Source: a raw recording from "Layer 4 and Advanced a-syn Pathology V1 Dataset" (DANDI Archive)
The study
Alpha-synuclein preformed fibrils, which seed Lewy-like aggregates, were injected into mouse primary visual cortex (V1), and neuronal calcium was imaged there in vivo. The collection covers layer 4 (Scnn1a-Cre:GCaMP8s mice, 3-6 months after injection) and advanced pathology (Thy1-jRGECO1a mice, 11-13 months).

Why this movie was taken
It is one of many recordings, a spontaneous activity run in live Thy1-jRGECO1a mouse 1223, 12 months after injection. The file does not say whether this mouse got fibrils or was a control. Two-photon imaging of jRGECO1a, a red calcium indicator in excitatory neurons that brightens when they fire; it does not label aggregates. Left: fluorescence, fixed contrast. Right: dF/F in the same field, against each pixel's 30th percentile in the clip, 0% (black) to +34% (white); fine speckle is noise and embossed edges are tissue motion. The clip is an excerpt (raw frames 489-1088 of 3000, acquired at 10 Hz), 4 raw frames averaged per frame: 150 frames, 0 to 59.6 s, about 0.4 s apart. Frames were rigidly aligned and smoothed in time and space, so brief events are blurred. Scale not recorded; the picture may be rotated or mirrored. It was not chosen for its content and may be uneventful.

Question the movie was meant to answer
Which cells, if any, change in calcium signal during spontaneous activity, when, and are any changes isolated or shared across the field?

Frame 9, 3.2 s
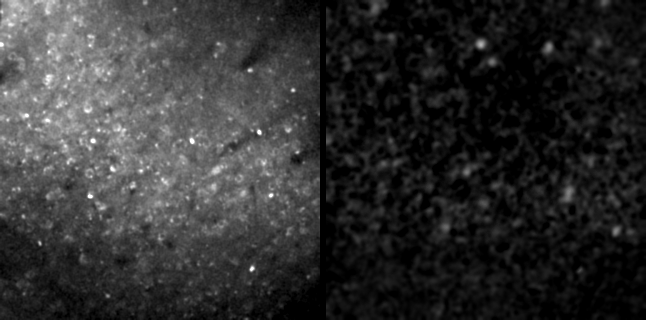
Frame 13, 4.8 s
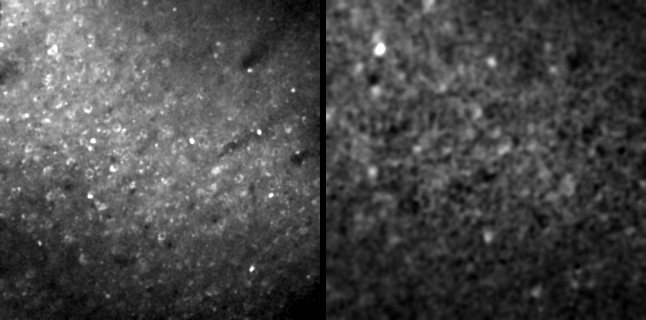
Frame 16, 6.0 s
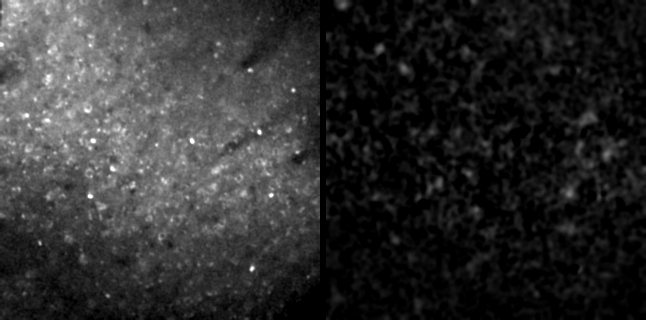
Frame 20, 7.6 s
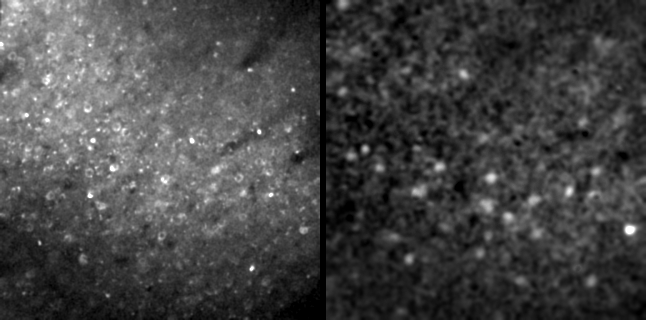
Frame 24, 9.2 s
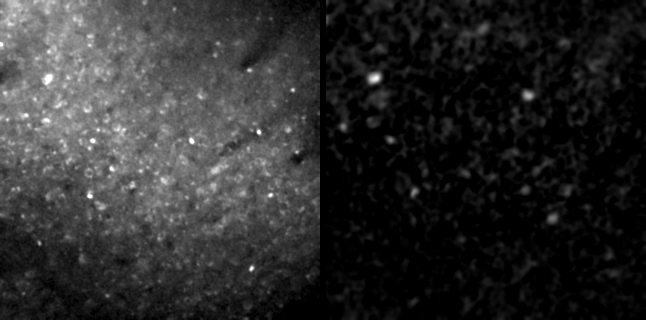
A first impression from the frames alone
Shared rises end in abrupt, field-wide collapses, while many build up in a staggered way. Seen: neuropil goes from raised to near baseline across most of the field within about one displayed frame, clearest from 16.8 to 17.2 s; the notes record similar drops at 3.2, 6.0, 11.6, 21.2 and 28.8 s. Several onsets are regional and spread over two or three frames (6.8-7.6, 10.0-10.8 s). Temporal smoothing should soften the drops, so the true falls may be sharper. Established: in cortical slow oscillation, the switch to silence can be more synchronous than the switch to activity. Inference: an active termination mechanism, such as inhibition or a brain-state switch, may end these rises. Motion could also create abrupt falls.

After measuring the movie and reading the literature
Shared cortical dimmings are no sharper than brightenings
The background glow of this patch of mouse visual cortex rises and falls together every few seconds, and in 19 rises and 19 falls measured we found no difference in speed or in how evenly the change spread, so a special abrupt 'collapse' is not supported at this time resolution.

The decisive test, slopes at raw 10 Hz, could not be run: only frames averaged over 0.4 s and smoothed were available. What follows holds at that resolution.

The first reader saw background activity across visual cortex collapse together after building up in patches, and proposed that something switches it off. The shared fluctuations are real: the field rises and falls by about 3-16%, 63 background patches move together with median r 0.85, and all six named drops fall within measured declines.

The asymmetry is not the rule. In this clip 19 rises and 19 falls each took a median 0.52 s from 20 to 80%, and patches crossed halfway with the same 0.15 s spread. Restricting to the frames the reader named gives 0.54 s for 8 rises and 0.52 s for 9 falls. Four spontaneous clips from three mice give 68 rises and 67 falls at 0.54 s each. None of five other movies has significantly faster or more even falls; the gratings clip of this mouse leans the other way by one measure.

Some results lean towards the reader. Three of the six named drops, including the clearest at 17.2 s, were steeper and more even than the rise before them. Large steps numbered 22 down against 16 up, mean spread was wider in rises (0.26 vs 0.18 s), and mouse 1160 leaned to faster falls (p=0.10). None is significant.

Could the tests have seen it? Delaying real patches by 0.2 s on rises was detected every time, by 0.1 s in 35% of runs. Rises of 0.8 s against falls of 0.1 s were caught in 96% of simulations, 0.6 against 0.1 s in only 19%. Averaging could hide a fine asymmetry but not create one.

Artefacts do not explain the fluctuation. Image shifts do not track it (rho -0.04), although motion measures share 24% of its variance. Stable bright puncta do not follow it (slope -0.13, CI -0.37 to 0.16), whereas an injected gain change pushed them to 0.86. The display's black floor makes falls look like extinction, but acts equally on rises, so it does not account for the impression. A few asymmetric events probably do; that is inference.

Coherent, state-dependent neuropil fluctuation in V1 is known (PMC5519560), and the idea that the switch to silence is the most synchronous event is in print (PMC4712264). The record reports nothing on this, treatment is unknown, and cause is untested, so no link to alpha-synuclein can be drawn. Nothing is left as new.

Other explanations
1) Active, synchronous termination (inhibition or state switch). For: a review says the switch to Down may be the most synchronous event (PMC4712264); 3 of 6 named drops fit; large steps 22 down vs 16 up. Against: 19 vs 19 symmetric; a tile lag of SD 0.2 s would have been detected. Mechanism untested. About 0.12 that an asymmetry, mostly finer than 0.2 s or confined to some events, is hidden.
2) Tissue motion or focus. For: regressors R2 0.24; shift change larger in falls than rises; image correlation vs signal rho -0.33. Against: rho -0.04 between change and shift change, quiet frames move as much as falls, image correlation rises at the main fall (0.949 -> 0.956), puncta do not dim. About 0.05 as main cause.
3) Laser or detector gain. For: the amplitude of fine image structure does scale with the field (slope 0.49, r 0.81), which gain would give, as would co-active cells. Against: stable puncta slope CI excludes about 0.86, the value with injected gain. About 0.03.
4) Averaging and smoothing. 4-frame means plus 1-2-1 smoothing spread an instant step to 0.46 s both ways. They cannot create an asymmetry (symmetric filters) but can hide one.

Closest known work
Nearest: PMC5519560 (opened, passages): V1 layer 2/3 neuropil fluctuations coherent to at least 200 um, dependent on brain state. Same: shared V1 neuropil signal. Differs: OGB/GCaMP6s; rise and fall shape not covered in the passages read. What is left as new: nothing beyond an aged jRGECO1a example.
PMC9950142 (opened, passages): neuropil calcium in anaesthetised Thy1-GCaMP6f somatosensory cortex follows the LFP; Up/Down states near 0.9 Hz in the passage read. Differs: area, indicator, faster rhythm, LFP recorded.
PMC4712264 (opened, passages): review; the transition to Down may be the most synchronous event, citing Volgushev 2006 and Mochol 2015 (not opened). Not seen here.
PMC8643497 (opened, passages): striatal fibril seeding raises spontaneous activity in S1; pairwise correlation rises in whisking, not when stationary. Differs: area, measure.
PMC6181368 (opened, passages): Thy1-jRGECO1a half-decay 110-180 ms, so the indicator can follow such falls; it accumulates in lysosomes, a plausible identity of the stable puncta.

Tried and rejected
A first shift measurement failed on a software argument, replaced by a least-squares fit. A median field trace was quantised; timing was redone on means. A first tile simulation used tiles cleaner than the data and was replaced by lags added to the real tiles. Our first draft blamed the display floor for the one-sided impression; a check shows the floor acts equally on rises, so that was withdrawn. Long 20-80% times (16.4-18.8, 32-36 s) are two-stage events.

